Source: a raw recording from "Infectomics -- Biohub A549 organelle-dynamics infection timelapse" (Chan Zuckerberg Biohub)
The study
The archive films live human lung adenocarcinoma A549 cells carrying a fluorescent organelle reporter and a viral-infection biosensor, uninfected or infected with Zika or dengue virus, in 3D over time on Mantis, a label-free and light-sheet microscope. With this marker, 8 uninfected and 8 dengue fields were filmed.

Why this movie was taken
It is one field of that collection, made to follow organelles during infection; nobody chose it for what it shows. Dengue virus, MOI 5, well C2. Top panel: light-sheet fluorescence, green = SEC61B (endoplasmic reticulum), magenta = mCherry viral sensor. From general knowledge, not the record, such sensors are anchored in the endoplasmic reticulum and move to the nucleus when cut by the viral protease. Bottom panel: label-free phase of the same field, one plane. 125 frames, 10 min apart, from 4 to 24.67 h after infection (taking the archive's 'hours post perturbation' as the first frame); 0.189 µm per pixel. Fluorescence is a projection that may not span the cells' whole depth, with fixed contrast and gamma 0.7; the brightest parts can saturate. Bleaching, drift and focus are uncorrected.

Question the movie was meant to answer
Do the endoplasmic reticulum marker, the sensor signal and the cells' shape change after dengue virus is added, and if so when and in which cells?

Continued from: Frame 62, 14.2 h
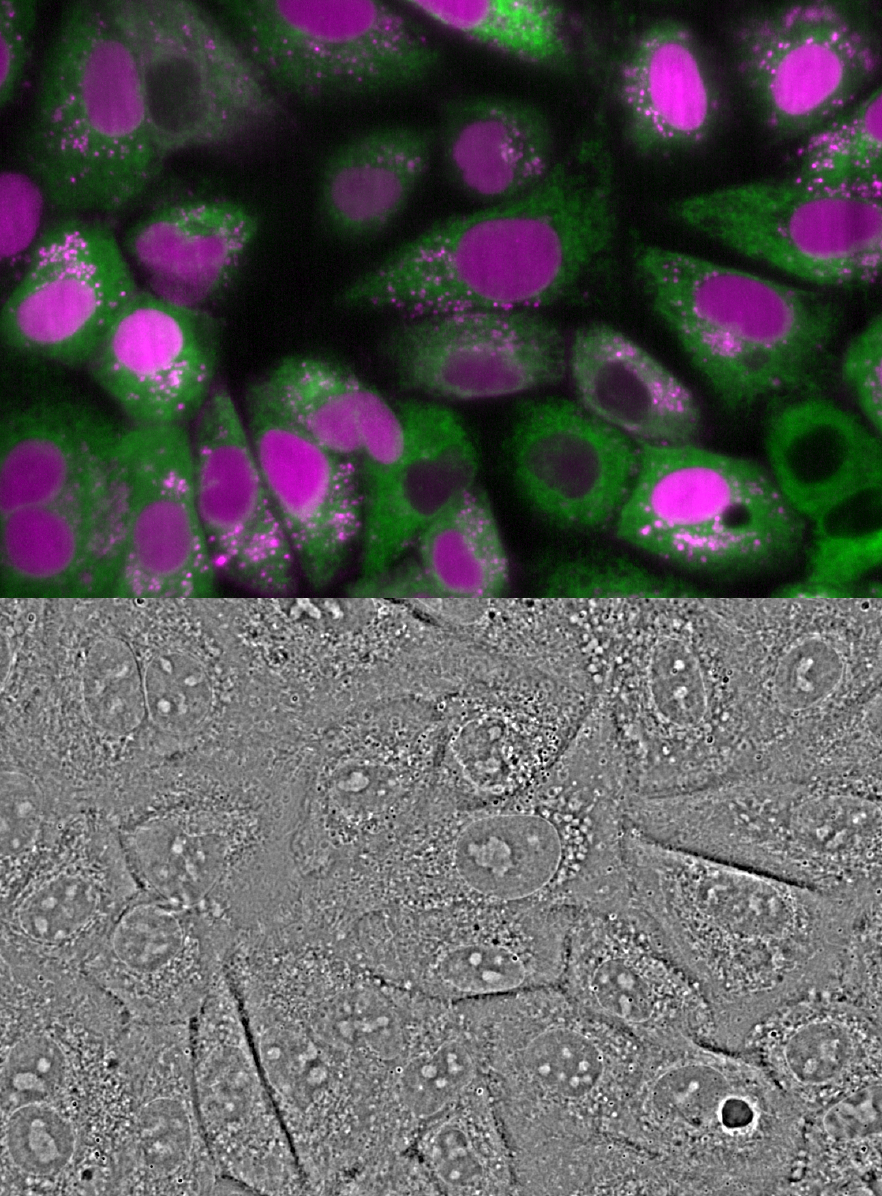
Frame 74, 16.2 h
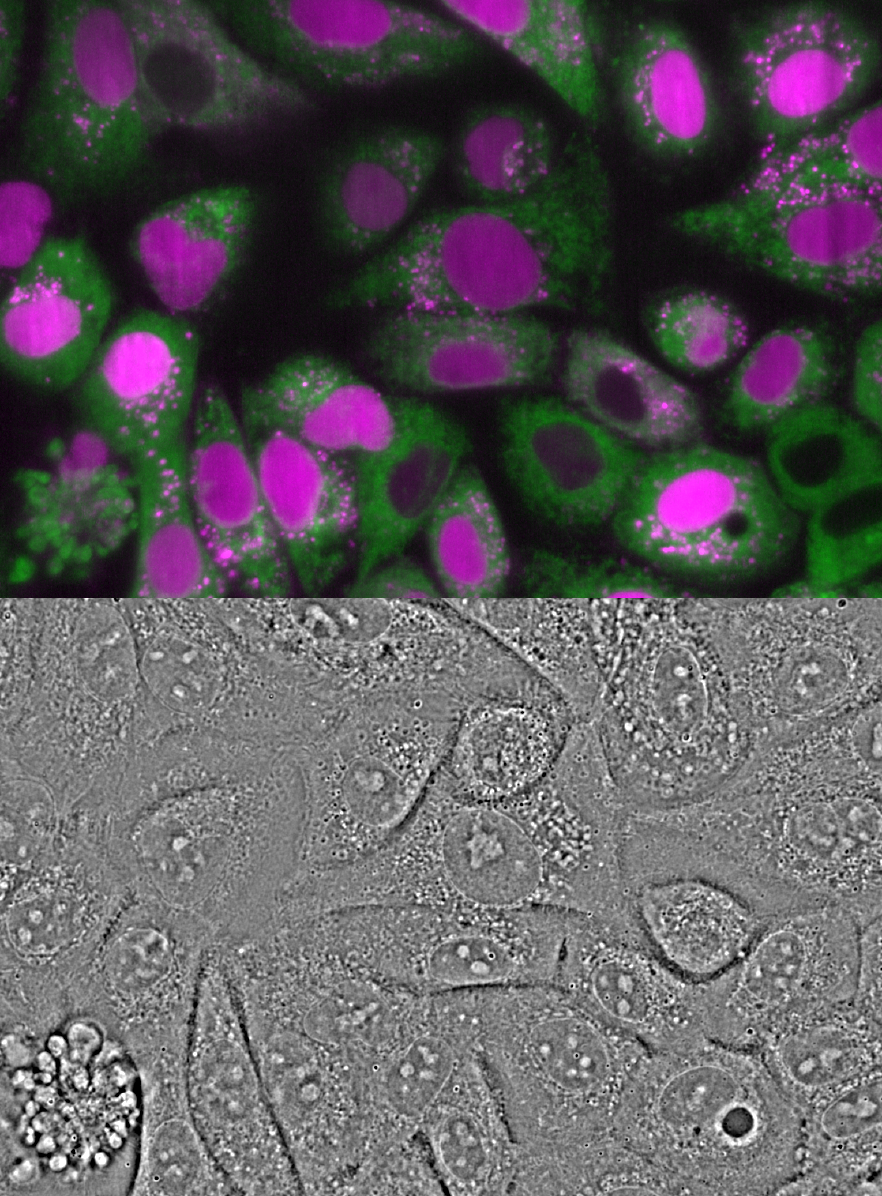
The first clear cell death appears: the lower-left cell with two touching nuclei, probably binucleate, is still flat at 15.5 h but by 15.7 h has pulled in and begun blebbing, and by 15.8 h it has erupted into blebs, many containing SEC61B. By 16.2 h only a small, compact sensor-positive nuclear body stands out. Such abrupt collapse suggests apoptosis, with caspase-driven actomyosin contraction. Dengue may be the cause, but its nuclear sensor was only moderate and brighter responders stay intact, so sensor level does not predict death here.

A right-hand responder instead divides. By 14.8 h it has rounded, and its nuclear sensor has dispersed around a dark chromosome zone; by 15.5 h two daughters hold nuclear sensor again. Sensor accumulation therefore does not preclude mitosis. One daughter flattens while its sister stays rounded at 16.2 h, an unusually slow recovery for this field.

Nuclear sensor still climbs in the left narrow cell and its left neighbour, and now in one of the two sisters born near 4 h; the other sister stays dark. The flat central cell has levelled off at a moderate signal, while the SEC61B-bright cells stay dark. Cells thus differ in start and plateau, consistent with staggered protease activity and unequal reporter stores.

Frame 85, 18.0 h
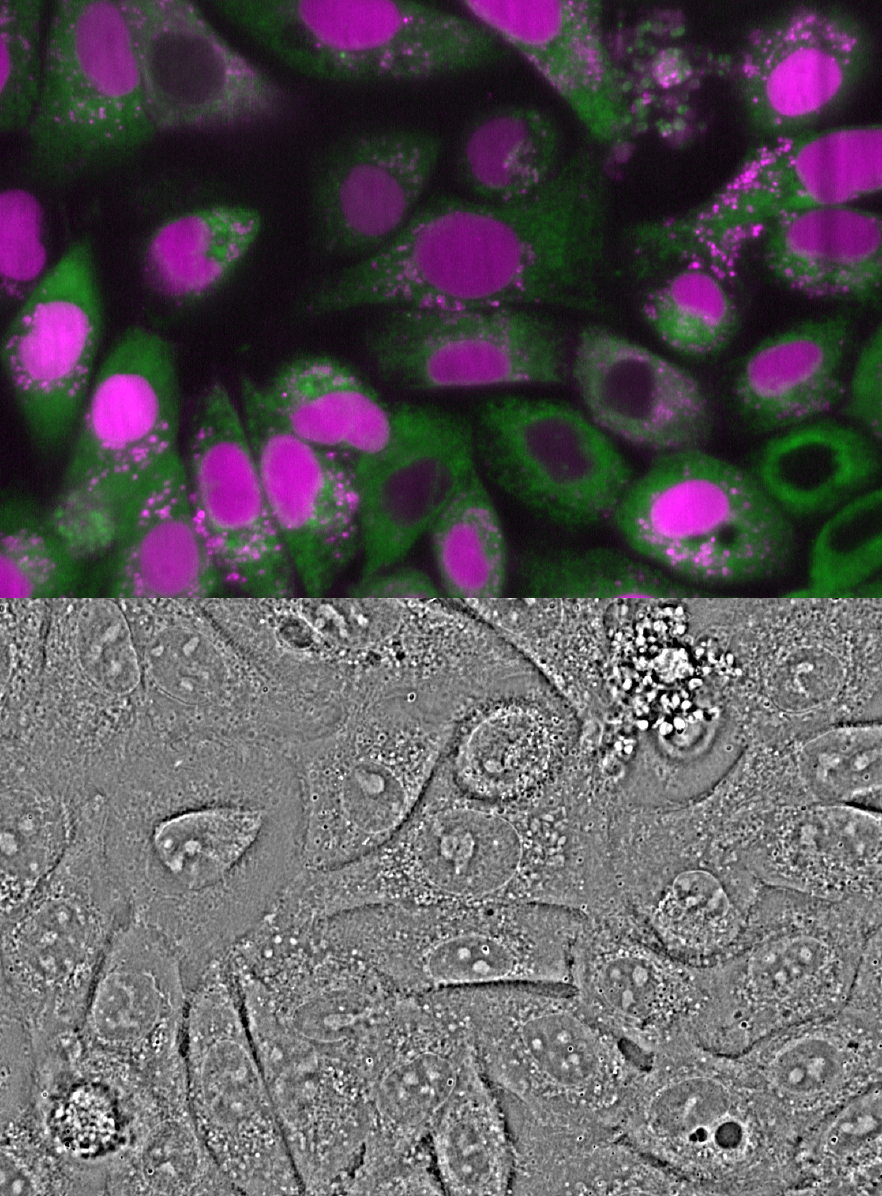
A second cell dies, this time a strong early responder: the inner of the two upper-right cells is spread with a bright sensor-filled nucleus at 16.7 h, but by 16.8 h it has collapsed into blebs. This again resembles apoptosis. Its nuclear sensor seems to dim at 17.0 h, but a compact sensor-filled body reappears among the blebs by 17.2 h, so the nucleus probably moved out of view and shrank while retaining much of its sensor. Its equally bright neighbour survives, so high nuclear sensor is compatible with death but does not set its timing; dengue remains a likely, unproven cause. The first corpse shrinks as neighbouring cells move into its space.

In the isolated left-centre cell, the cell body progressively contracts and thickens, while granular SEC61B-marked ER packs into a deepening nuclear indentation. Contraction alone could crowd the ER: uninfected cells also show compact bodies and ER-filled nuclear indentations, so this is not a specific sign of viral remodelling.

The slow daughter regains a clear nucleus and nucleoli yet remains compact, with its ER mainly on one side. SEC61B-bright cells still lack strong nuclear sensor, so responses remain uneven. In the vacuolated responder, the roughly 5 µm body persists while small bodies beside it come and go, perhaps by repeated fusion and fission.

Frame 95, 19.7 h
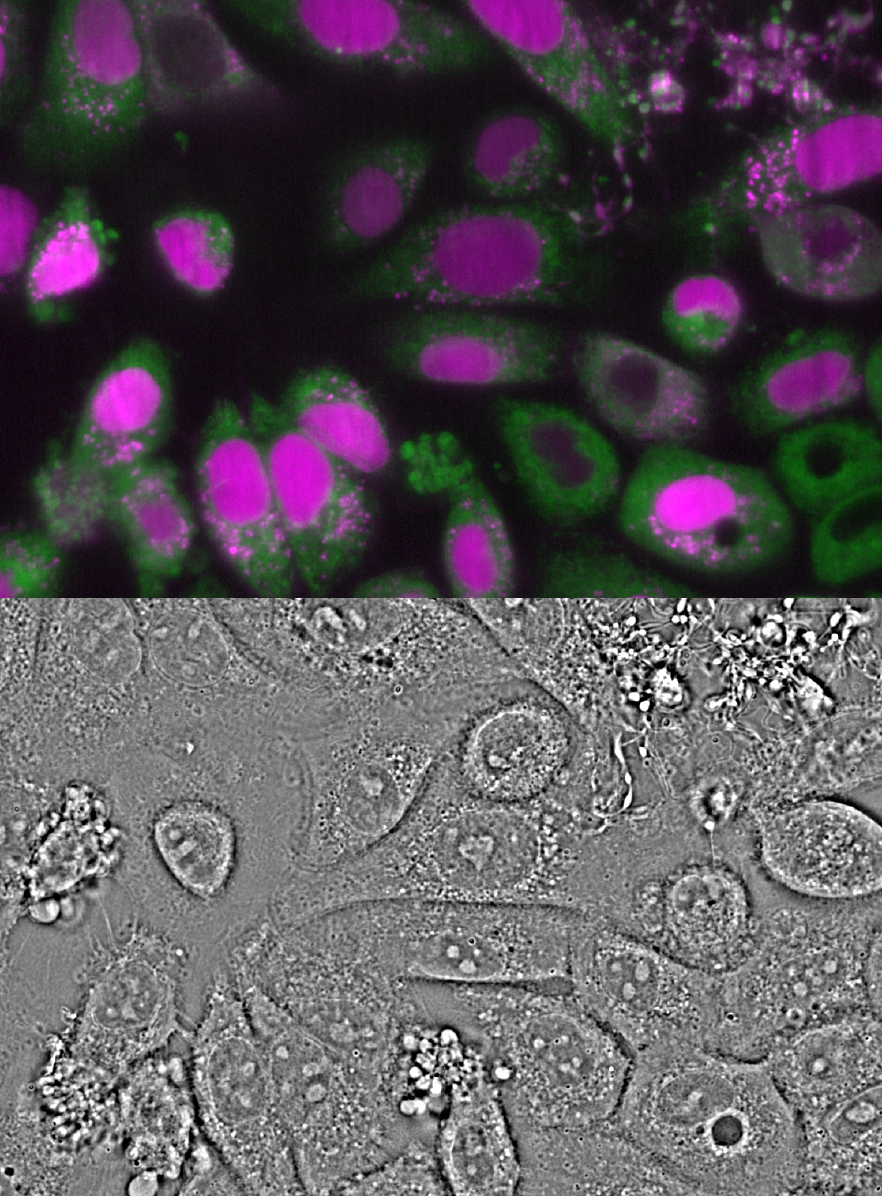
Cell death now spreads quickly and is not confined to strong responders. The remaining upper-right responder erupts into blebs by 18.2 h, and its remains scatter among beaded strands. The SEC61B-bright cell below the centre, whose nucleus stayed almost free of sensor, is intact at 18.8 h but a cluster of SEC61B-filled blebs by 19.2 h. By 19.5 h the upper cell of the left-hand pair has collapsed around a compact, sensor-bright nuclear mass, and at 19.7 h a moderate responder beside the first corpse is shrinking and blebbing. Apoptosis fits these abrupt collapses. The dark-nucleus death could reflect a poor reporter, bystander signals or ordinary loss.

A right-hand responder instead rounds up smoothly and, by 19.5 h, releases its nuclear sensor around a dark central zone, so it is probably entering mitosis. The left-centre cell and slow daughter keep compacting, with ER pushed to one side of the nucleus. In the vacuolated responder the large body persists with a small one still beside it, so whatever exchange links them has not consumed either.

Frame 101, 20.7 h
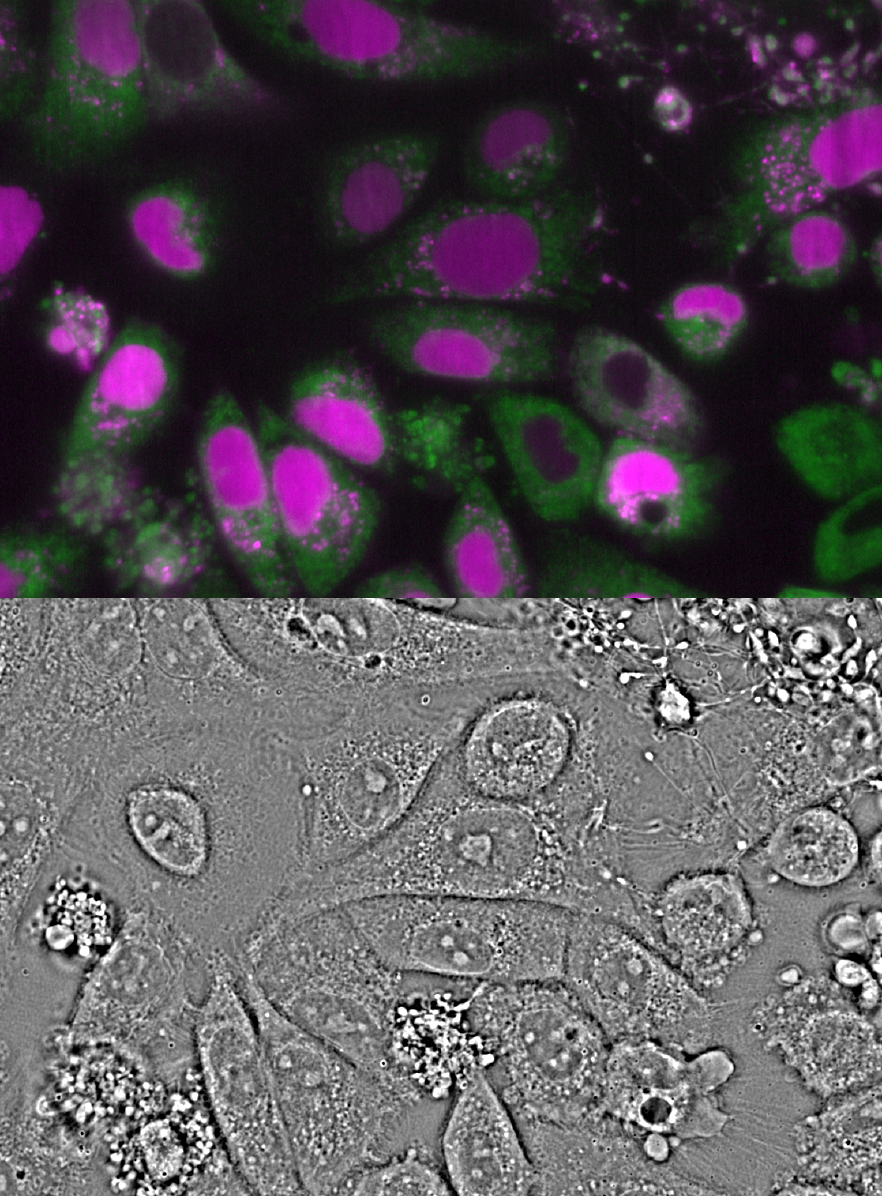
Rapid death reaches more responders, while another still completes mitosis. The vacuolated responder stays spread until 20.5 h, then contracts within 10 min into a cell with large blebs; its nucleus still holds sensor and its vacuole persists, so the nuclear envelope has not yet leaked widely. The flattened daughter of the 15.3 h division, lying above the SEC61B-bright cells at the right edge, collapses between 20.3 and 20.5 h, and SEC61B-filled blebs remain. It had spread normally after mitosis, whereas its compact slow sister still lives, so failure to respread does not mark the daughter that dies first. In the left-hand pair's dead upper cell, sensor breaks into several bodies by 19.8–20.0 h, consistent with apoptotic nuclear fragmentation. The dying cell beside the first corpse loses its nuclear sensor outline by about 20.2 h.

The mitotic cell changes shape at 20.2 h, probably during cytokinesis, and by 20.3–20.5 h a smaller round daughter has regained nuclear sensor; its sister is not clearly visible and may lie beyond the field edge. Accumulated sensor again appears not to block division.

In the left-centre cell, the nucleus bends further around the crowded ER, resembling the slow daughter. These cells remain compact without fragmenting, so ER-nuclear deformation can long precede death, if it leads there.

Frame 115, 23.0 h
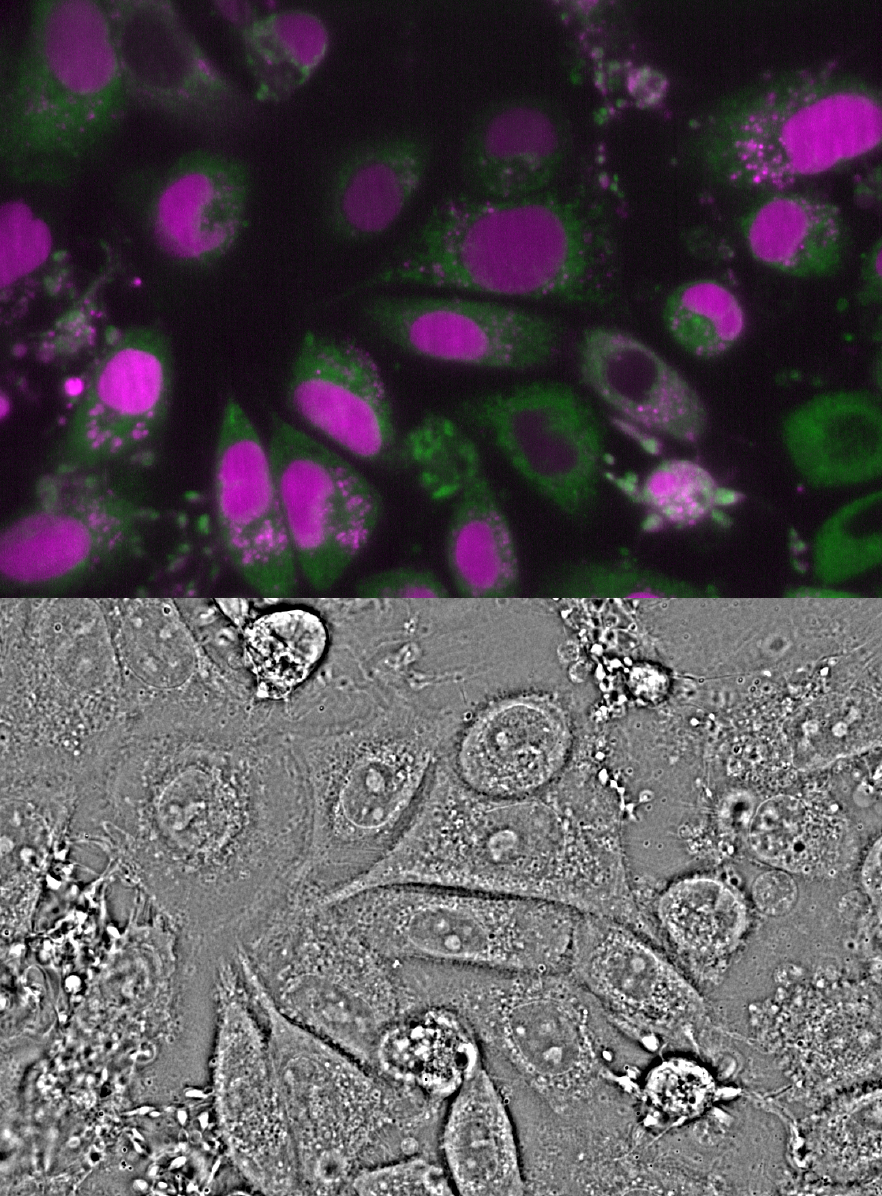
Dying cells break down further while one long-compacted survivor recovers. In the vacuolated responder the nucleus shrinks by 20.8–21.0 h to a compact sensor-bright remnant, as in apoptotic condensation, while large blebs lacking ER take up faint sensor. By 21.5 h sensor has spread through the rounded body, so the nuclear envelope has leaked, yet the compact remnant still stands out at 23.0 h within a small corpse with SEC61B-containing projections. The spread upper-centre responder has collapsed into blebs by 21.0 h; the rounded body there later, still holding a sensor-filled nucleus, is probably its remains. The SEC61B-filled blebs below the centre give way to a rounder, swollen body by 21.8 h, which fits secondary necrosis, when a corpse's membrane fails and it takes up water; fused or engulfed fragments could look similar.

The left-centre cell instead flattens again, its sharp phase edge fading and its nucleus broadening. Its compaction and ER-filled indentation were therefore not a committed step toward death. The recently divided right-hand daughter also spreads, while the slow daughter stays compact.

Sensor puncta persist in the narrow pair and the left pair's survivor without a sustained gain, so they show no clear build-up late in infection. The surviving SEC61B-bright sister still has a dark nucleus, so responses remain uneven.

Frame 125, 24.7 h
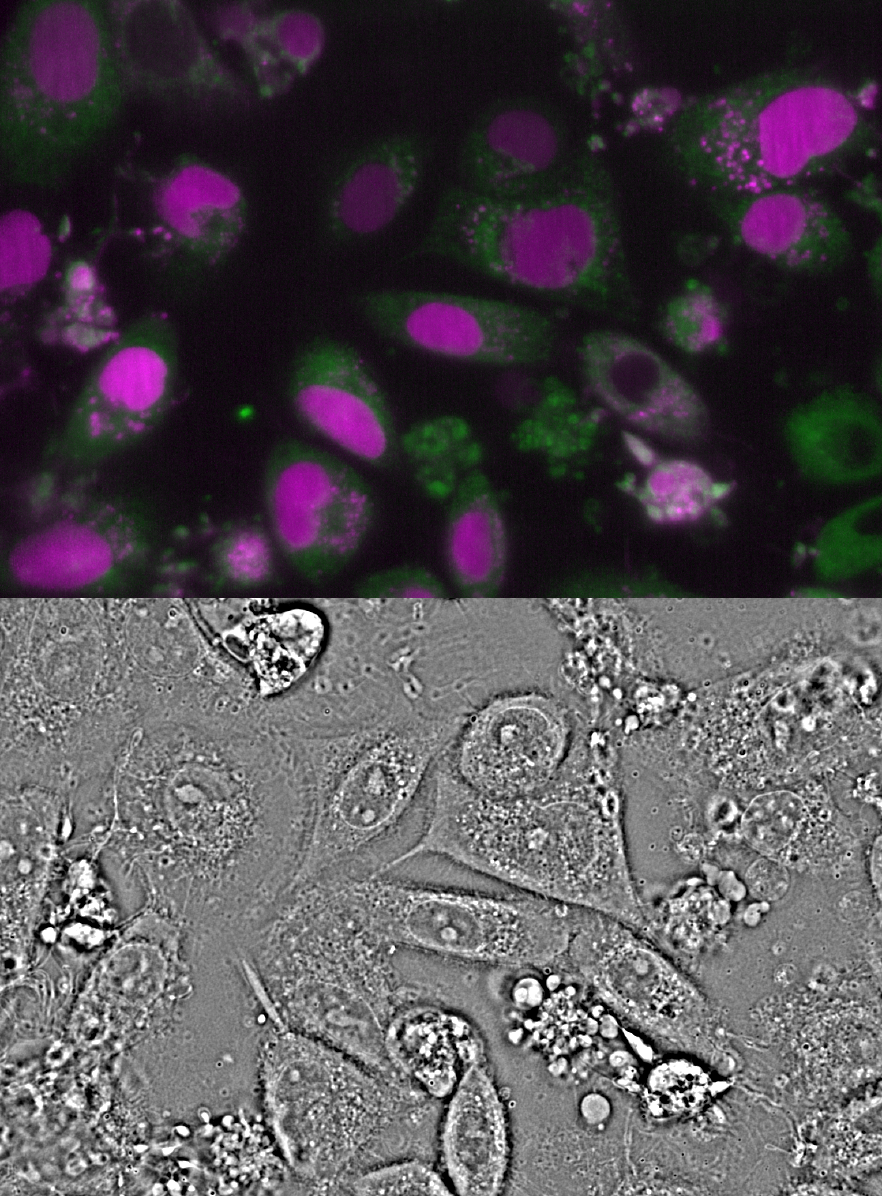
Death continues in cells with very different sensor histories, so nuclear sensor still does not predict who dies. The left narrow cell, a late responder, is spread with a sharp sensor-filled nucleus at 23.0 h; by 23.3 h it has pulled in and sensor has spread through its body, so its nuclear envelope has probably failed quickly. Its adherent neighbour survives, its nucleus notched beside ER and puncta.

The remaining SEC61B-bright sister, whose nucleus never filled with sensor, narrows by 23.8 h, rounds by 24.2 h and erupts into SEC61B-filled blebs by 24.3 h. Both sisters have now died this way, perhaps from infection their scarce reporter missed, or from bystander signals. The slow daughter, compact since its division, also blebs by 24.5 h, leaving only a small sensor remnant by 24.7 h. Its flattened sister died about four hours earlier, so both cells of that division are lost. Since the left-centre cell recovered from similar compaction, that state has no fixed outcome.

Many responders remain spread with sensor-filled nuclei. By now at least twelve cells have died here. Of two uninfected fields filmed over the same hours, one lost about three cells and the other at most one, and no nucleus filled with sensor, so staggered sensor gain fits dengue protease and infection is the likely driver of the extra deaths.

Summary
Dengue translates and replicates on the ER, which SEC61B marks here. If the sensor has its usual design, viral protease frees mCherry to enter the nucleus.

At 4–7 h the cells had reticular ER, perinuclear sensor puncta and only faint nuclear haze. Several divided normally, with ER cleared from chromosomes and envelopes rebuilt within about an hour. From about 8 h, after a slight drift, sensor rose in selected nuclei. It spread to many cells by 14.2 h and began later in others, while a few nuclei stayed dark. This fits staggered protease activity and the roughly 8 h onset of a comparable sensor in dengue-infected U2OS cells (PMC9640912). Accumulated sensor did not stop some cells from dividing.

Abrupt, apoptosis-like blebbing began at 15.7 h and became frequent from 18 h. It struck strong, moderate and dark-nucleus cells, at least twelve in all. Some corpses later swelled or leaked sensor, but many sensor-filled cells were still spread at 24.7 h. Some cells also compacted or had nuclei indented by ER, but so did uninfected cells.

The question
The movie answers most of it when set beside uninfected fields. Sensor changes most clearly: nuclei near 0.1–0.3 of display range at 4.0 h reach 0.3–0.9 in most responders by 14.2 h, whereas tracked nuclei in an uninfected field fade from about 0.12 to 0.06 and never fill. The exceptions are the SEC61B-bright cells, one sister born near 4 h and one upper-left cell. Shape changes later, with collapse from 15.7 h and corpses at 19.7 and 24.7 h; one uninfected field lost about three cells and another at most one. A dengue well without the sensor also lost only a few cells per field, but its infection cannot be verified, so dengue is the likely cause of the excess death, not a proven one. ER changes are weakest: ER beside indented nuclei is not specific, and viral remodelling is not resolved. SEC61B dims alike with and without virus until about 14 h, as bleaching would give, then falls further here as cells die; no gain like the ER expansion reported in U2OS cells is visible.

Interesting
1. Sister cells can share or split sensor fate. The left mitotic cell's daughters both became responders and the SEC61B-bright cell's both stayed dark, but of the sisters born near 4 h, one began filling its nucleus after about 13 h while the other, despite ample puncta, faded like an uninfected nucleus through 24.7 h. Virus may be partitioned unequally, or infection may follow division. Moderately sure, given semi-automatic tracking; test with lineage tracking and endpoint viral RNA and NS3 staining.

2. Both SEC61B-bright sisters died without nuclear sensor filling. They carried little sensor, and their faint nuclear signal roughly doubled between 9 and 16 h while uninfected nuclei did not rise, so a scarce reporter may have missed infection; bystander signals or SEC61B overexpression may also kill. The deaths are clear, the cause is not; test with viral staining, a caspase reporter, cytokine blockade and uninfected bright cells.

3. Compaction with ER-indented nuclei ended in recovery in the left-centre cell but death in the slow daughter, whose normally spread sister had died four hours before. Uninfected cells show the same form, so it is probably a reversible stress, post-mitotic or cytoskeletal state, not a stage of infection. Confident of the fates, unsure of the mechanism; test with actin, centrosome and ER-stress reporters plus contractility inhibitors.

